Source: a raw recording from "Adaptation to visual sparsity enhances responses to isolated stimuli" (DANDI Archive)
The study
The authors use two-photon calcium imaging in the optic lobe of living, head-fixed fruit flies viewing light and dark patterns, to ask whether neurons of the ON (brightening) and OFF (darkening) motion pathways adapt to stimulus sparsity, that is, whether contrast changes are rare and isolated or dense.

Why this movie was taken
It is one of many recordings across cell types (here T4/T5; others include Mi1, Tm3 and Tm2), not chosen for what it shows. A subset of direction-selective T4/T5 neurons, labelled by SPARC (R59E08 SPARC-I-GC6f; R42F06), expresses GCaMP6f (brighter = more calcium) in a 2-7-day-old female. One optical plane. Top: fluorescence, background subtracted. Bottom: change from each pixel's median in this clip (grey none, white brighter, black dimmer). The clip is one minute starting 1.0 min into a 17-min recording: 195 frames, each averaging 4 raw frames, about 0.31 s apart at the stated 13 frames/s (the file also gives a conflicting rate of 3). Both panels are smoothed. Stimulus identity and times, scale and orientation are not recorded. Speckle is photon noise; paired black and white edges may be tissue motion; faint stripes may be stray stimulus light. Bleaching was not corrected.

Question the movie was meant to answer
Does calcium in individual labelled T4/T5 neurons change during visual stimulation, and if so where and when?

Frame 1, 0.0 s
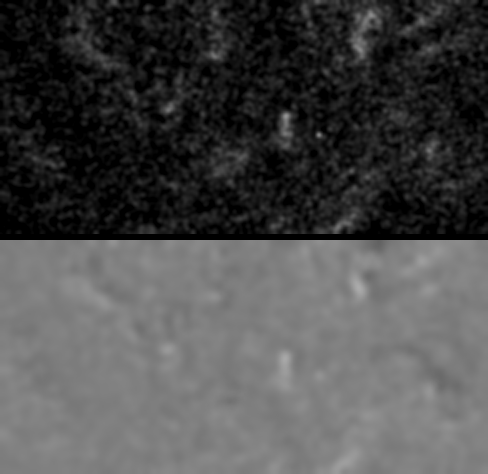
T4 and T5 neurons are the first direction-selective cells of the fly's ON and OFF motion pathways. From other work, T4 dendrites in the medulla combine inputs including Mi1 and Tm3 to detect moving bright edges, T5 dendrites in the lobula do the same for dark edges using inputs including Tm2, and both send axons to the lobula plate, where four layers each carry one direction. Depolarisation opens voltage-gated calcium channels, and GCaMP6f reports the calcium that enters. The experiment asks whether these signals depend on how rare or dense contrast changes are. SPARC labels only a random subset, so single cells' processes can stand apart from their neighbours.

Most labelled processes are at low calcium here, since GCaMP6f is dim across the plane, as expected of T4/T5 without an effective stimulus. A few short, separate segments, probably pieces of axon terminal or dendrite, are brighter. The rod-like one near the centre is above its own clip median along its whole length, with no matching dark flank, so its calcium may be modestly raised. The brightest process, near the upper edge, and the curved strands pair light with dark, which suggests the tissue sits slightly displaced. One frame cannot show whether a stimulus is driving any of this.

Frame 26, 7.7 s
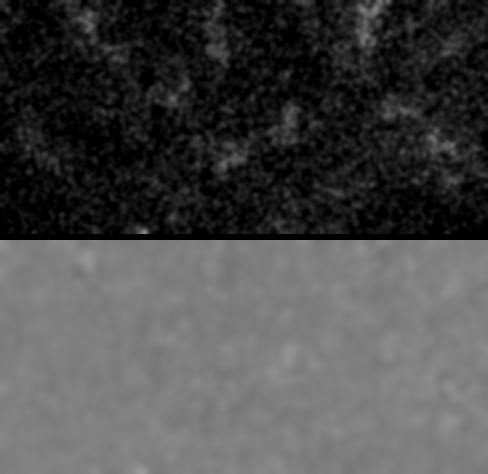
The labelled T4/T5 processes stay near baseline, with no shared calcium rise that would suggest strong drive to many of them at once. The paired light and dark flanks are gone by 1.2 s, and the curved strand that was faint at the start is back, which supports the earlier reading that the tissue was displaced and then settled.

The rod-like process is still above its median at 1.2 s, after that shift, then fades toward it by about 2.5 to 3.7 s while its neighbours do not dim with it. This favours calcium being cleared from one process, probably by pumps and buffering after a weak depolarisation. GCaMP6f alone usually decays faster, so calcium influx may have tapered off, though slow focus drift could also contribute. Its faint return at 7.7 s is close to noise.

Short segments of the upper curved strand brighten at 6.5 s and are back near median by 7.7 s, possibly a small local transient or residual motion. Neither change can be tied to a stimulus.

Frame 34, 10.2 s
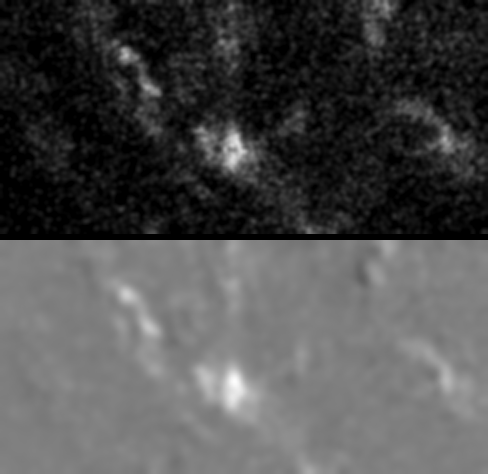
Several labelled T4/T5 processes now raise their calcium strongly and in sequence, the first clear activity in the clip. All are near baseline at 9.2 s. By 9.8 s a beaded process, probably an axon terminal with its boutons, is brightest, and a neighbouring cluster has begun to rise. By 10.2 s the beaded process is fading while the cluster peaks and the curved strand beyond it brightens. The upper-edge process shows paired flanks, so the tissue has shifted slightly, but these rises are too large and one-sided to be motion alone.

Depolarisation probably opened calcium channels in different cells at different moments. The staggered order would fit an edge crossing their receptive fields in turn, since T4/T5 arrays are retinotopic, but differing direction preferences could also produce it, and stimulus timing is unknown.

The rod-like process does not join in. Its faint return, which I called close to noise, persisted to about 8.9 s, so it may have been a weak real signal.

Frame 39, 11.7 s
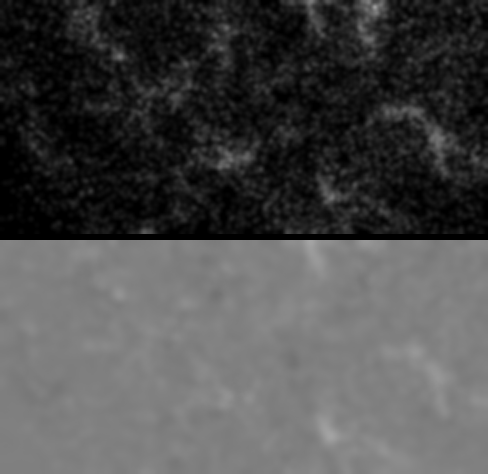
The first-activated T4/T5 processes are clearing their calcium while activity passes to others, so the response is a series of brief, local transients. The cluster loses much of its signal by 10.5 s and is near its median by about 11.4 s. This is roughly GCaMP6f's own decay, so calcium influx probably stopped soon after the peak as the cell repolarised. The beaded process fades more slowly, perhaps because some input persisted.

The curved strand is strongest around 10.5 to 10.8 s and still slightly raised at 11.7 s. A thin process between it and the cluster, dim at 10.2 s, rises from 10.8 s and stays up. Because this late responder lies between earlier ones, the order is not a simple sweep across the plane, which weakens my single-edge reading; different preferred directions, ON or OFF preference, or several stimuli would also fit.

Another process by the upper edge brightens only at 11.7 s, too recently to separate calcium entry from a tissue shift.

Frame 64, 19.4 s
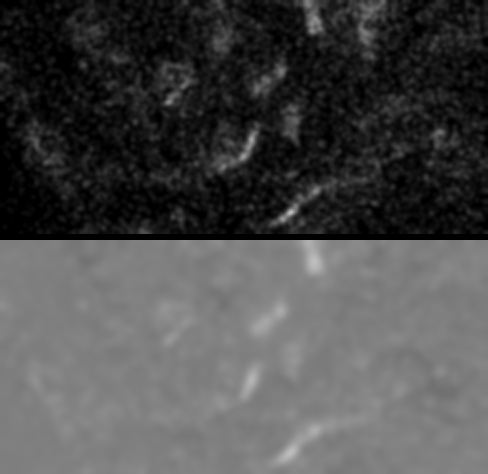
The labelled T4/T5 processes fall quiet, show weak local signals, then begin a stronger response that builds from cell to cell. By 12.9 s the curved strand, the thin process and the upper-edge rod that rose at 11.7 s are all near their medians, consistent with calcium clearance after input ended. From about 15 to 18 s a bouton-like spot on the brightest upper-edge process is raised repeatedly, and the rod-like process near the centre rises briefly at 14.8 s and again at 16.6 to 16.9 s. Because their surroundings barely change, weak depolarisation of single cells is plausible for both.

The strongest response starts at the upper edge. The rod that was active at 11.7 s takes up calcium again from 18.2 s, peaks at 19.1 s and is already declining at 19.4 s. A diffuse process between it and the centre brightens with it, and a bent process near the centre has risen by 19.1 s. Staggered rather than simultaneous onsets would fit a moving pattern reaching their receptive fields in turn, though stimulus timing is unknown. A long thin strand also appears, and its changing outline leaves room for a depth shift there.

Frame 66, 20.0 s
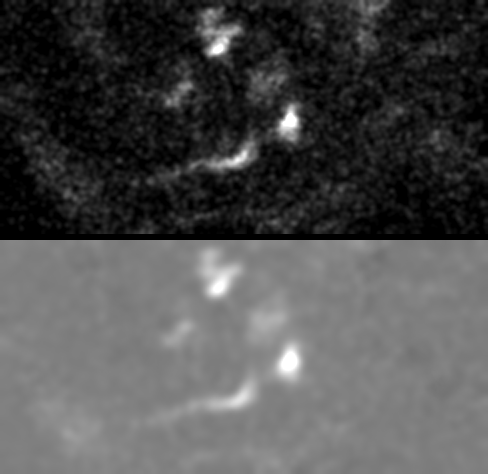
At least two T4/T5 processes now take up calcium strongly, about one frame apart. The compact, rod-like process near the centre goes from dim at 19.4 s to very bright at 19.7 s and stays bright. A branched process toward the upper edge, still dim at 19.7 s, lights up at 20.0 s. Both were already faintly visible in place, so rapid calcium entry through voltage-gated channels explains these jumps better than tissue sliding into focus. Their branched or lumpy shapes would fit axon terminals or dendritic tufts. The stagger suggests that each cell received effective input at a different moment, though stimulus timing is unknown.

The bent process beside the compact one reaches its highest level at 20.0 s, while the compact process is at its peak, and a thin neurite becomes visible leading away from it. Calcium may be rising along one cell, but the changing outline leaves room for some depth shift.

The upper-edge rod fades in steps from 19.1 s to near its median at 20.0 s, as expected of GCaMP6f once calcium influx stops. Activity has therefore passed from that cell to the compact and then the branched process, which keeps a moving stimulus in play.

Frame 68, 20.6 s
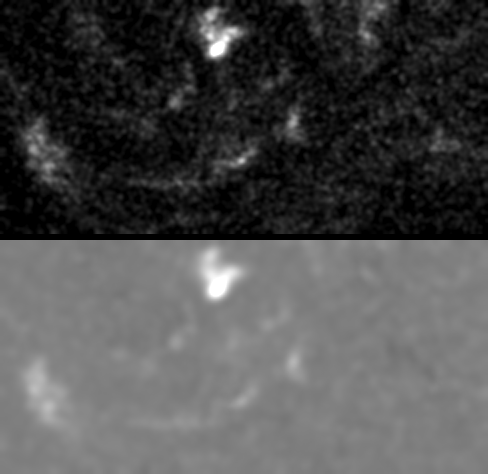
The active T4/T5 processes move on quickly: the branched process near the upper edge reaches its calcium peak while the compact process is already clearing. The branched process is brightest at 20.3 s and still high at 20.6 s, keeping its shape and place, which supports real calcium entry into one cell. The compact process roughly halves its added signal with each frame between 20.0 and 20.6 s, about as fast as GCaMP6f decays, so its calcium influx probably stopped around 20.0 s.

A broad process on the far side of the thin neurite rises at 20.3 s and holds through 20.6 s. The active cells have now peaked in an order that runs across the plane: upper-edge rod at 19.1 s, compact process at 19.7 to 20.0 s, branched process at 20.3 s, then the broad process. T4/T5 terminals are retinotopic (PMC8769539), so a bright or dark edge sweeping over their receptive fields is plausible, although the stimulus is not recorded.

The bent process and neurite fade with the compact process, in keeping with one shared cell. The neurite resolves into two strands at 20.3 s, so a neighbouring cell or a slight depth change may contribute.

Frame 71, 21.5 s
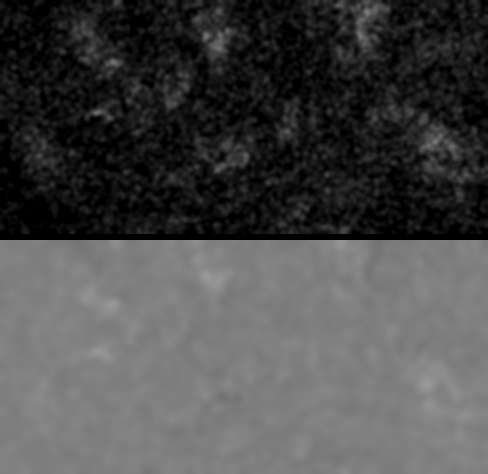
The T4/T5 burst ends here, as the active processes clear their calcium and no strong new response replaces them. The branched process near the upper edge loses more than half of its signal between 20.6 and 20.9 s, then declines further to slightly above its median by 21.5 s. Its decay is close to that of the compact process a moment earlier, so its calcium influx had probably stopped by about 20.6 s, leaving buffering, pumps and GCaMP6f unbinding to set the rate. No shift in depth is needed to explain it.

The broad process beyond the thin neurite declines over the same second while staying in place, which supports a calcium transient there. The thin neurite is nearly lost by 20.9 s, as expected if it too is clearing calcium, though it was too faint to exclude movement.

A small process below the branched one, modestly raised at 19.7 to 20.0 s, brightens again at 20.9 s and is near its median by 21.5 s, perhaps a weak, repeated depolarisation. Other faint patches around 21.2 to 21.5 s are too weak to call activity.

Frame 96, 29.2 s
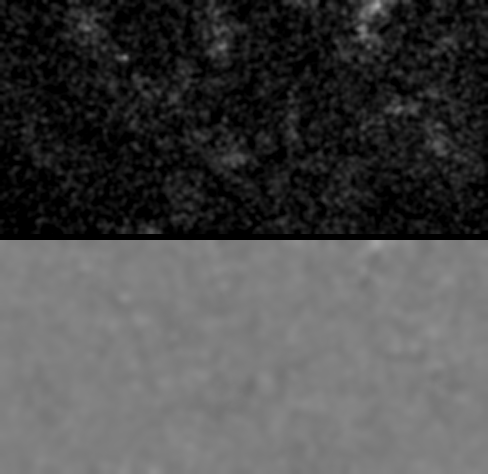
The labelled T4/T5 processes complete their recovery from the burst and then stay mostly at low calcium, with one weak paired signal on the way. A small oval process below the branched one brightens between 22.5 and 23.4 s, and at 23.1 to 23.4 s the branched process near the upper edge rises weakly with it. Both hold their places without a dark flank and are back near their medians by 24.0 s. Brief, weak depolarisation of two cells, or of two parts of one cell, would fit. At 22.8 s an arched strand sharpens beside a dark flank, so a small movement probably explains much of that change.

From 24.0 s the processes sit near their medians, consistent with calcium clearance and little effective input. Small flickers at 28.0 and 29.2 s, including an edge-paired one in the brightest upper-edge process, are close to noise or motion. This quiet cannot distinguish an absent stimulus from one that these cells ignore, such as motion in non-preferred directions.

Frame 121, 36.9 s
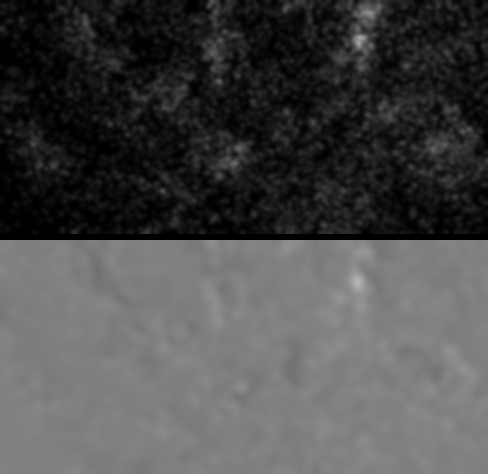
Several T4/T5 processes show weak signals during a tissue displacement, and one gives a clear calcium response that outlasts it. From 31.1 to 32.9 s the tissue is shifted sideways, as paired flanks across the plane show. During it the central rod rises at 31.1 to 31.4 s, then a thin process and the patch at the end of the arched strand brighten at 32.0 to 32.6 s. Calcium entry is possible in all three, especially as the last two were also active together after 10.5 s, but the displacement leaves their cause open.

A branched tuft below the upper-edge processes is the better case. It is near its median at 32.3 s, highest at 32.9 s and still raised across its arbor at 33.2 to 34.2 s, after the tissue has returned. The signal shrinks to a bouton-sized spot by 35.7 s and is near its median at 36.9 s. Because this decline outlasts GCaMP6f's own decay, depolarisation was probably prolonged or repeated. The narrowing outline could reflect slower clearance at one site, or a small depth change.

At 36.9 s a spot on the brightest upper-edge process rises, but flanks on its neighbour leave movement possible.

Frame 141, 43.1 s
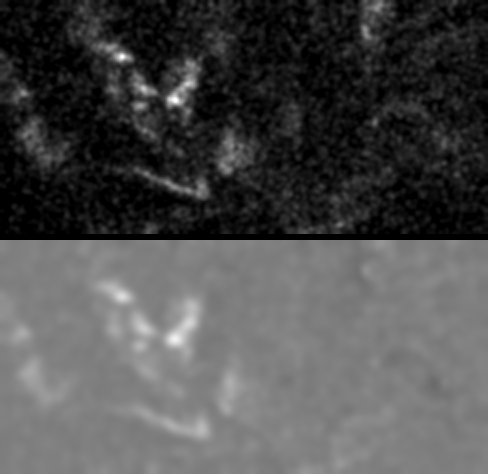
The central T4/T5 cluster that was active at 10.2 s gives a strong, sustained calcium response, then a different set of processes takes over. At 38.8 s a thin neurite, the process at the plane's edge and the central rod brighten faintly for about a frame. The cluster rises at 39.1 s, peaks in two bouton-like lobes around 40.3 s and is still raised at 42.5 s. Because it holds its place and far outlasts GCaMP6f's decay, prolonged or repeated depolarisation is likely. A diffuse band leading away from it may be its neurite, slightly out of focus.

At 42.8 s a beaded process near the centre and a thin neurite light up together, and by 43.1 s a second beaded process, in the place of the one that opened the 10 s response, is bright too. Calcium entry into several cells is likely, and their near-common onset suggests shared input. The neurite is barely visible at low calcium, so a rise within it could explain its appearance; the small sideways shift of the tissue means a change of depth cannot be excluded. Most processes on the opposite side stay quiet, so the response is regional, perhaps retinotopic.

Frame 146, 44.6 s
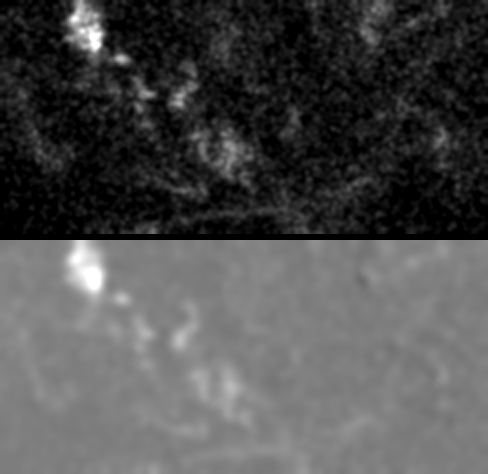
The active T4/T5 processes now probably take up and clear calcium in alternation, about once a second. The lumpy upper-edge process is bright at 43.4 s, falls to under a third of that rise at 44.0 s and is brightest at 44.3 to 44.6 s. The beaded process nearer the centre does the opposite, weak at 43.4 s, strongest at 44.0 s and weak again at 44.6 s, and the thin neurite largely rises and falls with it. Each loses roughly half of its added signal per frame. GCaMP6f can follow that: its decay half-time is about 0.3 s in hippocampal dendrites (PMC5138832).

Repeated depolarisation of different cells in turn would fit, as when successive bars of a pattern cross neighbouring receptive fields. T4/T5 cells have been driven with gratings passing at one cycle per second (PMC5582866), but the stimulus here is not recorded.

Tissue rocking in depth is a weaker explanation. On the opposite side the arched strand and the brightest upper-edge process stay near their medians, and the small sideways shifts do not follow the alternation. A local depth change could still help reshape the neurite and the clump near the centre.

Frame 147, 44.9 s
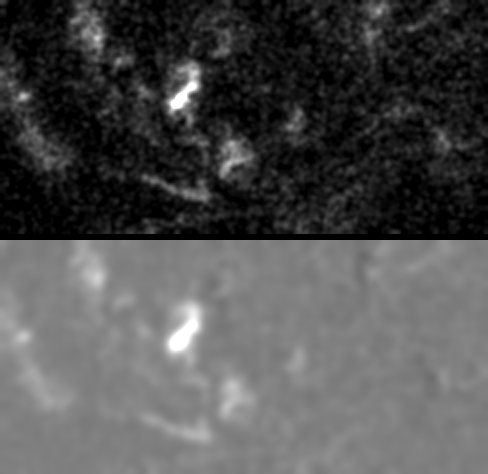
The alternation among the labelled T4/T5 processes repeats, with the beaded process near the centre again taking up calcium as the lumpy upper-edge process clears its own. The beaded process becomes the brightest in view, as at 44.0 s, and the thin neurite brightens with it, so both may receive the same input or belong to connected parts of one cell.

The lumpy process loses nearly two thirds of its added signal in one frame. The branched process cleared just as steeply at 20.9 s, so GCaMP6f decay after calcium influx stops is enough to explain it, without a change of depth. The broad process at the plane's edge, which also responded around 20.5 s, rises together with a bouton-like spot beside it, so calcium entry there in step with the beaded process is plausible.

The brightest upper-edge process and the arched strand on the opposite side stay near their medians, which favours recurring input to particular cells over rocking of the whole plane. The clump near the centre changes outline, however, so some local movement is possible.

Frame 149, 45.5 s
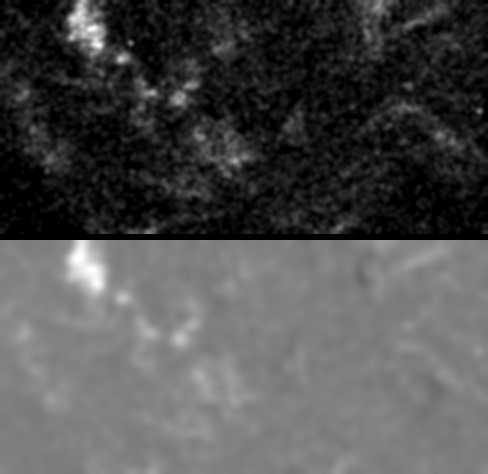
Calcium responses now pass in order through neighbouring T4/T5 processes, from the centre toward the upper edge. The beaded process near the centre is declining at 45.2 s as a bouton-like spot and a bent segment between it and the lumpy process flare. By 45.5 s these linking pieces have lost about half of their signal and the lumpy process is brightest. Each process rises and fades in its own place within about 0.6 s, as GCaMP6f can.

A pattern moving across adjacent receptive fields would produce such a travelling order, since T4/T5 arrays are retinotopic. The linking pieces lie where the beaded process of the 10 s response was, and they lit together then while the lumpy and central beaded processes stayed low. They are therefore probably pieces of one process, separate from its two neighbours.

The thin neurite fades with the central beaded process, which suits shared calcium but could also reflect a small change of depth, as could the altered outline of the central clump. The arched strand on the opposite side does not change beyond noise, so the plane as a whole has not clearly moved.

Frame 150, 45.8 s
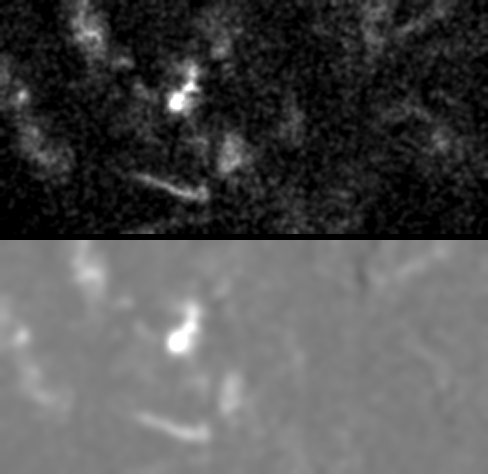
The T4/T5 cycle starts again, about 0.9 s after the last, as calcium rises in the beaded process near the centre and falls in the lumpy upper-edge process. The beaded process has now peaked at 43.1, 44.0, 44.9 and 45.8 s, each time with the thin neurite and, more weakly, the broad process and bouton-like spot at the plane's edge. Such regular, repeated calcium entry in the same cells is what a drifting or flickering pattern would produce, with each cell depolarised once per cycle and GCaMP6f having just time to decay between cycles. At about three frames per cycle the true period is uncertain, and a faster rhythm could look this slow.

The other candidate is tissue rocking in depth, perhaps through muscle pumping. It would have to change several processes a few-fold while leaving others in the same plane, including the brightest upper-edge process, nearly unaffected, so it is less likely. The compact form of the clump near the centre in these frames still allows some movement. Without stimulus times, the pattern driving the cycle cannot be identified.

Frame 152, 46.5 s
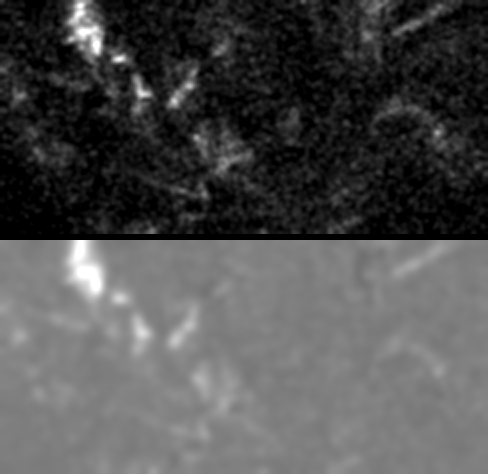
The labelled T4/T5 processes repeat the calcium sequence seen from 44.9 to 45.5 s. At 46.2 s the bouton-like spot and bent segment flare while the beaded process near the centre is only beginning to decline, and by 46.5 s the lumpy upper-edge process is brightest. The order centre, linking pieces, lumpy process has therefore recurred, each following the last by roughly a quarter of a cycle of about one second.

A fixed order with fixed delays is expected if a periodic moving pattern crosses the receptive fields of neighbouring cells with similar preferred direction. The bent segment and beaded process hold their places as they dim, and the beaded process fades over about 0.6 s, within reach of GCaMP6f decay. The thin neurite fades with it.

Rocking in depth remains possible as a contributor, since the clump near the centre spreads into a different outline. However, the brightest upper-edge process and the arched strand on the opposite side do not follow the cycle. A straight strand near the upper edge is also visible here, perhaps through its own slower calcium rise or a gradual drift.

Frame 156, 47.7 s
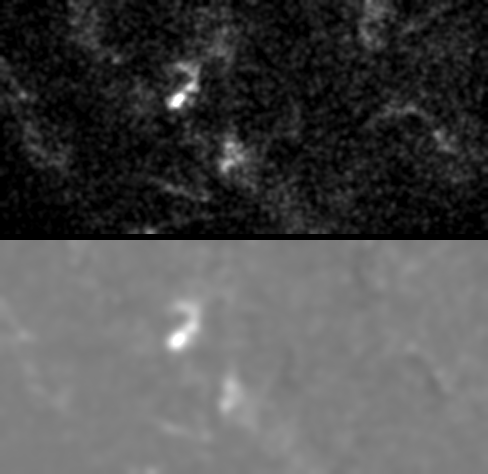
The T4/T5 cycle ends here, leaving one process to take up calcium steadily as the others clear theirs. The lumpy upper-edge process roughly halves its added signal with each frame from 46.5 s and is near its median by 47.7 s, about as GCaMP6f decays after influx stops, and the linking bouton-like spot and bent segment fade with it. The beaded central process, lowest at 46.8 s, climbs in place through 47.7 s, brightest in one bouton-like swelling. Sustained or repeated depolarisation would fit.

The roughly 1 s rhythm did not continue: at 46.8 s the beaded process did not flare as it had in each earlier cycle. Cyclic signals giving way to a steady rise in one cell could mean that the stimulus changed, perhaps in direction or form, but no stimulus record can confirm it. The thin neurite stays faint while the beaded process is brightest, so the two are not strictly coupled.

The clump near the centre stays modestly raised throughout, as it has since about 39 s. A hooked branch of the beaded process becomes visible at 47.7 s, through calcium filling it or a slight depth change.

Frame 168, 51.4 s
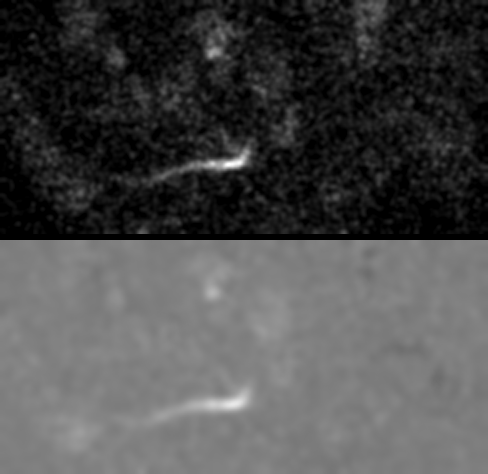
The beaded T4/T5 process near the centre sustains its calcium signal until about 49.5 s, then clears it. It stays bright in place for nearly 2 s, longer than GCaMP6f alone would hold a brief response, so prolonged or repeated depolarisation is likely. Its signal drops by 50.2 s and nears its median by 50.8 s, while the neighbouring clump keeps its place and dims much less. This favours the end of calcium influx in one cell over a plane-wide shift.

At 51.4 s a different set of processes begins to respond. A long neurite with a bent end becomes bright beside the clump within one frame, in the place and shape of the bent process and neurite that lit up beside the compact process at 20.0 s. The branched process near the upper edge, its companion then, is also starting to rise. Calcium entry into the same cells again is therefore a plausible reason for the neurite's sudden appearance. The clump is no longer recognisable as a shape, so a change of depth could contribute, although the tissue shows no sideways step and the processes on the opposite side change little.

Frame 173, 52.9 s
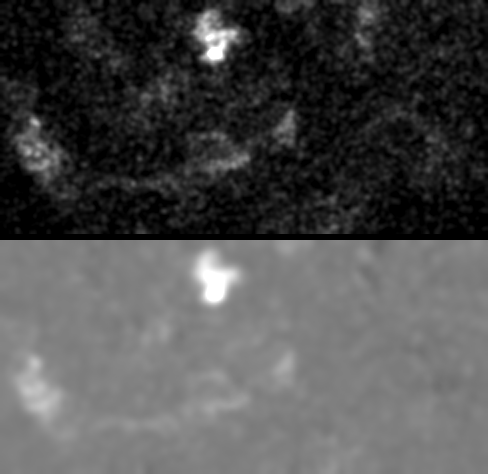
The labelled T4/T5 processes cycle about once a second again, but in a different set of cells. The strongest is the branched upper-edge process that responded at 20.0 s, in its earlier place; the lumpy process of 46.5 s stays near its median. The branched process flares in one frame at 51.7 s, falls to a third of that by 52.3 s, then flares again at 52.6 s. The bent neurite leads it, sharp at 51.4 and 52.3 s, with the compact process near the centre also raised at 52.3 s, and the broad process at the plane's edge follows, high at 52.0 and 52.9 s.

This order, neurite and compact process, then branched, then broad, is the order in which the same cells responded once from 19.7 to 20.6 s. A single moving edge then and a repeating moving pattern now would account for both. Rocking in depth would need to move these processes through focus while leaving the lumpy process and the brightest upper-edge process unchanged, so it is less likely, though small changes in the clump's outline allow some. Stimulus timing remains unknown.

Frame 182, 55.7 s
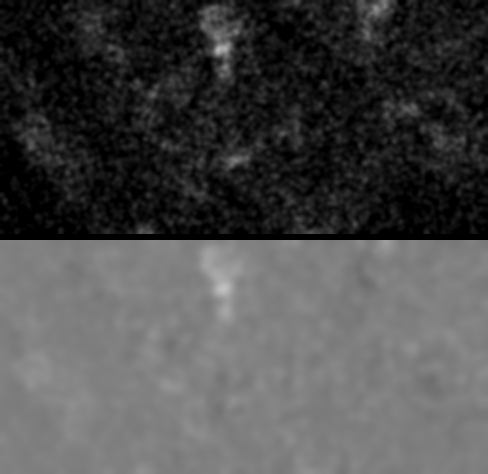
The branched T4/T5 process near the upper edge keeps receiving calcium in pulses for about 2 s more, then clears it. It never falls to its median between 52.9 and 55.1 s, but it dips deeply at 53.2 s and partly at 54.2 s and recovers each time, so depolarisation was probably repeated at about one cycle per second. The bent neurite and compact process peak when it is weaker, together at 53.2 s and around 54.2 to 54.5 s. The broad process at the plane's edge peaks later in the cycle, at 53.8 and 54.8 s. Fixed delays among these cells fit a repeating stimulus crossing their receptive fields in turn.

From 55.1 s the group declines together. By 55.4 s the branched process has lost half of its signal and the neurite, compact and broad processes are near their medians, while the arched strand on the opposite side does not change. A shared end to effective input is plausible, since the fall is within reach of GCaMP6f decay. The branched process now shows a narrow stalk, which could be its axon or dendrite, or a slight change of depth. By 55.7 s it alone remains clearly raised, weakly.

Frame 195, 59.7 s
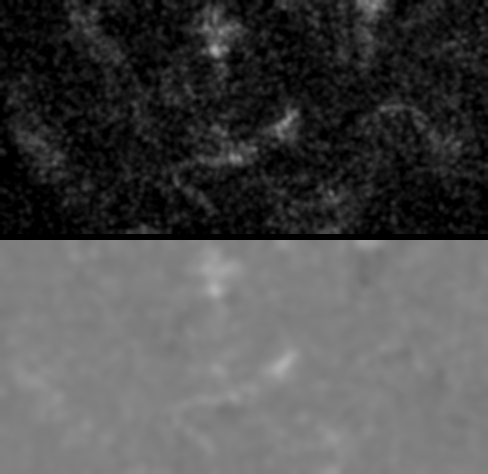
The labelled T4/T5 processes finish clearing calcium, stay quiet for about 2.5 s, then probably respond again. The branched upper-edge process is near its median by 56.3 s and remains so to 58.8 s, with a stalk visible. At 59.1 s its lobes flare far above median, and by 59.4 s they have lost about half of that signal. Rapid calcium entry followed by clearance fits, since the arched strand and central spot stay in place and the tissue does not shift. The broad process at the plane's edge rises with it, as it did after the branched process at 20.3 s, which suggests input shared by the same cells.

At 59.7 s the compact process near the centre, faintly visible in place before, brightens without a dark flank, so its calcium probably rises. A thin neurite with a bent end seems to lead to it, as at 20.0 s and 54.5 s, and may belong to the same cell. Here the compact process follows the branched one, the reverse of the 20 s order, which a different direction of motion or a separate stimulus could explain. Parts of the neurite came and went during the quiet period, so movement may contribute to its visibility.

